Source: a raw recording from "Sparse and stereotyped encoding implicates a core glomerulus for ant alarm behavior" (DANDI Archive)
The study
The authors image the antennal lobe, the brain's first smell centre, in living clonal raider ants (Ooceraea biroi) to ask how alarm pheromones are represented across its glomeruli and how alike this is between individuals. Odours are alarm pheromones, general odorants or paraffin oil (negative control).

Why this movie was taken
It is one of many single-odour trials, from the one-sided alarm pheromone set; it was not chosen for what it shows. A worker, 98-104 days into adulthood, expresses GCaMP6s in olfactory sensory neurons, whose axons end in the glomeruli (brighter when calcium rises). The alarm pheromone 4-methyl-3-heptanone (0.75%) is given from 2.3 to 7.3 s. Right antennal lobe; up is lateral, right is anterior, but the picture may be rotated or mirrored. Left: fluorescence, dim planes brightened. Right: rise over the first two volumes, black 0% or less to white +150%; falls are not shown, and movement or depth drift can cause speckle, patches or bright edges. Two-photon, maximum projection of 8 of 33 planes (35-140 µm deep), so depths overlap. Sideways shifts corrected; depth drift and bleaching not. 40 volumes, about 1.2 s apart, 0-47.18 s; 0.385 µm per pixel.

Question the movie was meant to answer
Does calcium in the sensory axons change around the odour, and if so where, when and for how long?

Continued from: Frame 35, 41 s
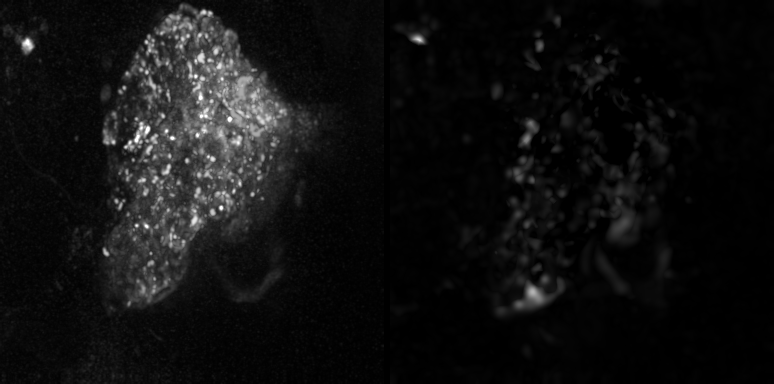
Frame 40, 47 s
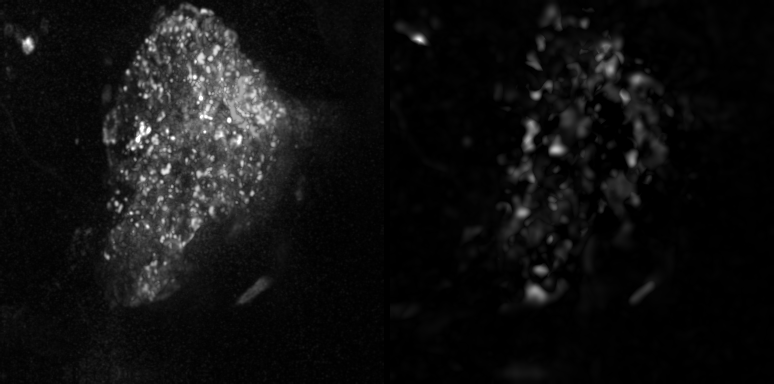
A ring-shaped glomerulus returns at the medial-anterior margin about 36 seconds after the pheromone ended, and its sensory axons may be firing spontaneously, although depth error contributes. At 44 s it has a closed rim and dark core with diffuse patches on both sides, is lost at 45 s, returns fainter at 46 s and is gone by 47 s. The loss and return follow displacement: the posterior-medial tip goes dark and recovers with it. Yet at 44 s the surrounding GCaMP6s puncta closely match those at 40-41 s, when the same rim was dimmer and hardly rose, so depth alone does not fully explain it. The weaker second ring could include calcium decay, but the curve outside the lobe differs, so depth is not fully matched.

The rim rises about 41% here, against 74% and 72% in the first two volumes of the pulse. A weaker ring without odour shows that one trial cannot exclude a chance event at onset, but the earlier response was much stronger and began as the odour did. The widespread rises at 47 s accompany another shift and do not show broad recruitment.

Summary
Olfactory sensory neurons in the antenna carry odour signals along axons into antennal-lobe glomeruli. Spikes there open calcium channels and brighten GCaMP6s, whose slow decay outlasts firing. At rest (0 s) the terminals formed dense puncta and some rims, with few rises. As 4-methyl-3-heptanone began (2 s), one ring-shaped glomerulus near the medial-anterior margin, about 8 µm across between rims, brightened by about 74%, with a diffuse patch beside it, while most of the lateral lobe stayed quiet. It was almost as bright at 4 s.

By 5 s the ring's rise fell to about a third as the lobe apparently shifted in depth. Such shifts recurred until 47 s, rearranging puncta and changing tissue outside the lobe, so many rises probably reflect displaced terminals. The ring reappeared at about 30-35% at 11-12 s, faintly at 18 s, and lay near its resting level at 22-25 s. Weaker rings at 30 s and 44 s came long after the odour. The posterior-medial tip mostly brightened with movement, at least in the first half.

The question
The movie answers partly. Sensory-axon calcium very probably rose in one glomerulus near the medial-anterior margin, perhaps with close neighbours, within one volume of odour onset (2.3 s). At 2-4 s its rim is brighter than at any other time, including later volumes in which the surrounding puncta match best, so displacement alone does not explain it. No volume shows convincing broad recruitment; the widespread rises at 6, 19, 29 and 47 s accompany displacement. Sparse activation fits other clonal raider ants, where a much stronger dose activated a median of two to four of about 500 glomeruli (PMC11265976).

Duration can be bounded only roughly. At 11 s the surrounding tissue again matches that at 2 s, and roughly half the rise remains, so calcium outlasted the pulse by about four seconds. It was near rest by about 22 s, but the course between is hidden by movement. In a second trial of this ketone in the same worker, no onset rise appears at this place, while terminals at the posterior margin brightened during the pulse. Repeatability is therefore doubtful, although depth may have differed. With no paraffin oil control here, odour specificity is untested.

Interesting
1. The response is a rim with a dark core. Sensory terminals may occupy the outer glomerulus, leaving the core to other neurites; in honeybees, stained sensory axons mainly reach the outer region (PMC4148592). I am fairly sure of the shape, less of its meaning. Label projection neurons and sensory axons together, and examine single planes.

2. The lobe's first large shift came during the pulse, and similar patterns recurred later, such as the same posterior-margin rises at 29 and 47 s. The brain may move reversibly, driven by muscle or haemolymph, perhaps as alarm behaviour. I am fairly sure of movement, and this worker's other trials also show shifts, but a link to the odour is a guess, given two baseline volumes. Film body movements with longer baselines and paraffin oil trials.

3. The ring at 44 s, about half as strong as the first, could mean spontaneous firing or a delayed afterdischarge in that glomerulus. It exceeds what the same place showed at 40-41 s at nearly the same depth, so confidence is moderate to low. Record without odour, co-expressing a calcium-insensitive red marker and registering volumes in three dimensions.

